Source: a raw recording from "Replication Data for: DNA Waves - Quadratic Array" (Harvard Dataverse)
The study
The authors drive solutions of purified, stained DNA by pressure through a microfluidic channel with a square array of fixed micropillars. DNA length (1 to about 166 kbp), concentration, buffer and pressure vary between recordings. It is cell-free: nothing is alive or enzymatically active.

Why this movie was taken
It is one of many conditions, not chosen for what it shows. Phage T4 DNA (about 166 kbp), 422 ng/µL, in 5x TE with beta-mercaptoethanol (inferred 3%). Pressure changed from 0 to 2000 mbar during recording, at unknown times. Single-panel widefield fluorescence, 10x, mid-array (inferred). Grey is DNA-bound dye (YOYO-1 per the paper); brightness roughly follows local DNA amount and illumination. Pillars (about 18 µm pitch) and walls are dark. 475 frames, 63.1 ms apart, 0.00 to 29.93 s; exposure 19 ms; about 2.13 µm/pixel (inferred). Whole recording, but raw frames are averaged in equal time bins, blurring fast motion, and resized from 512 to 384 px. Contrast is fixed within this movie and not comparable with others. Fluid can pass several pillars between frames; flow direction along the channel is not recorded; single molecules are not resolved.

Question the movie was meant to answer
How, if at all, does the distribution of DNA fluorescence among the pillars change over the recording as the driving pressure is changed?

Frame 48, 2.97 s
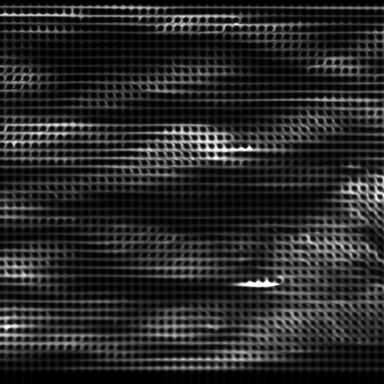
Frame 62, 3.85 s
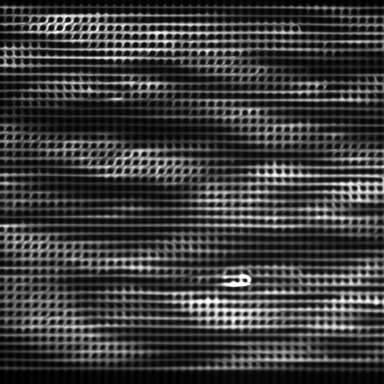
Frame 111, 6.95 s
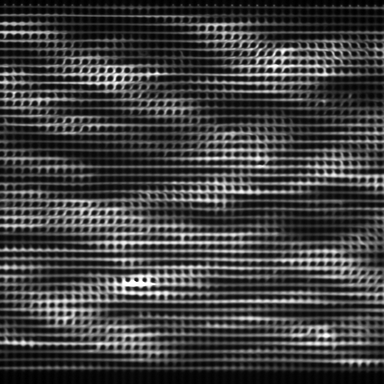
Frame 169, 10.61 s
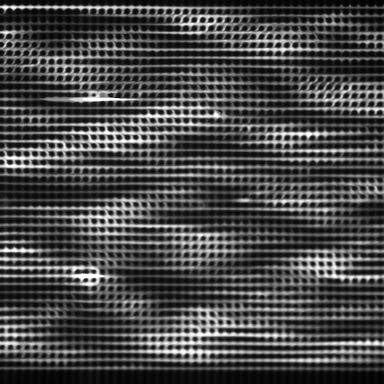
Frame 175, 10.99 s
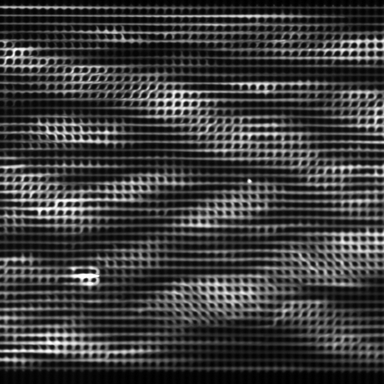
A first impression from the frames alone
DNA-poor lenses are bordered by threads that splay apart, as if DNA-bearing flow diverges around them. Seen: at 15.34 s the threads above the dark lens slope down to the right and those below slope up to the right. The borders at 2.53 s look similar, and 17.05 s shows it more weakly. Inference: with leftward flow, DNA above the lens moves up and DNA below moves down, so the flow splits around the lens as it would around an obstacle, although only ordinary pillars are there. The notes call these zones depleted or stress-diverted but do not link the void to opposite thread slopes on its two sides. Such a void could be a region of high elastic stress or a bypassed pocket that seeds the paired bands on its flanks. The thread slopes were read from only a few sampled frames.

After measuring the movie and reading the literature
Flow threads pinch into DNA-poor gaps on average
When concentrated DNA is pushed through a forest of tiny pillars, bright threads on average funnel into dark DNA-poor patches (137 of 147 patches in three movies) and features move faster there, so the patches do not behave like obstacles; no tracer beads were used to prove the flow itself.

The first reader saw threads above dark lenses sloping down to the right and threads below sloping up, and proposed that leftward flow splits around the lens as around an obstacle. The decisive test, tracer velocimetry, cannot be run on these recordings; what follows rests on thread geometry and the motion of fluorescent features.

The slopes are real but half read. They are visible at the left part of the lenses in frames 41, 243 and 244. On average they reverse on the right: upper-left -0.041, upper-right +0.031, lower-left +0.037, lower-right -0.032, where positive rises to the right. The net sign is that of threads pinching into both ends, the opposite of streamlines round an obstacle whichever way the flow runs. With frames about 1 s apart it holds in 52 of 56 voids in this movie, 18 of 18 at 1000 mbar and 67 of 73 at 0-1500 mbar; bright DNA-rich patches show the reverse in 150 of 163. Individual voids are untidy: all four quadrants agree in only 46 of 147, and at least three in 107. None shows the full obstacle sign.

Processing does not explain it. Brightness maps laid over the rest lattice give no signal, shifted frames give almost none, and it appears in consecutive raw frames and after averaging them by three.

Speed points the same way. In the 21 ms movie lane features shift by a centroid of 17.0 px per frame in the darkest tenth and 6.3 in the brightest; a synthetic texture of constant speed returns 10 px in every bin. Where threads are barely tilted the contrast falls to 17.9 against 9.5, so roughly twofold is the safer figure. The averaged movies keep the order. Vertical drift of the pattern follows thread tilt only weakly (rho 0.22), and coarse drift hardly depends on brightness.

I conclude that, on average and under these conditions, DNA-poor lenses are faster corridors and DNA-rich patches are slower zones that threads bend around. Seen: tilt and feature speed. Untested: that threads are streamlines, and that higher resistance of DNA-rich fluid is the cause. Tilt also follows band slope; my correction for this left 92% of the signal but used a weak predictor, so a purely band-based description survives, as do vortices without net cross-flow.

The source text could not be found. The nearest paper opened, PMC10603618, states as intuition that waves affect flow through higher local viscosity and asks for tracking. What is left as new is the measured void-centred geometry and speed order, a new case of ordinary physics.

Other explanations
1. Void as obstacle, stress block or bypassed pocket (reader): about 3%. For: the left half alone shows opposed slopes. Against: full obstacle sign in 0 of 147 voids; lane features are fastest in dark zones.
2. Tilt simply belongs to inclined bands, and voids are the spaces between them: about 25% as a sufficient description, and compatible with the best explanation. For: opposite sign to band slope in 94% of strongly inclined places. Against as a full account: 92% of the void pinch remains after removing tilt predicted from local band slope and brightness (0.140 to 0.129), but that predictor is weak (r = -0.15), so the rival is not excluded.
3. Threads show DNA orientation or lopsided vortices between pillars, not net flow: about 20%. For: related arrays show such vortices and orientation switching; the drift link is weak. Against: speed contrast persists where tilt is small.
4. Artefact: under 2%. Envelope null near zero and rest tilt near zero; it is present in consecutive raw frames (18 of 18) and after averaging these by three (17 of 17).

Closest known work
NEAREST: PMC10603618 (opened; same group, triangular pillars). Same: DNA waves; it offers as intuition that waves influence the flow by their higher local viscosity and asks for particle tracking. Left as new: the void-centred deflection pattern and speed ordering measured here. I found neither in the passages read.
PMC10893274 (opened). Same: quadratic-array waves, local orientation switching. Differs: no void-centred geometry in the passages read; its Fig. 7 caption (disordered array) describes a region switching 'from low to high DNA concentration and low to high flow velocity', which may pair high DNA with high speed, opposite to the trend here.
PMC9003297 (opened). Simulated polymer flow in a square array: depletion in high-shear layers feeds back on flow; pore scale, not many-pillar travelling patches.
PMC9611613 (opened). Viscoelastic fluctuations in DNA sorting arrays; no deflection map in the passages read.
PMC6368571 (abstract only). Elastic waves between two obstacles.

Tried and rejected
Coarse band slope against tilt: weak overall (r = -0.24; -0.15 with finer smoothing). Kymographs showed mixed slopes and fast streaks; no specks were tracked. An earlier estimate of a roughly fourfold speed contrast (peaks 12 and 3) was narrowed to about twofold after limiting to low tilt. Perfect four-quadrant voids are a minority, 46 of 147. Frames 41, 242 and 271 do not all show a clean pattern. Speed peaks in averaged movies sit near multiples of the 8.4 px pitch, so centroids were used. A check stopped at a plotting error after the main-movie numbers; a check covers all movies.

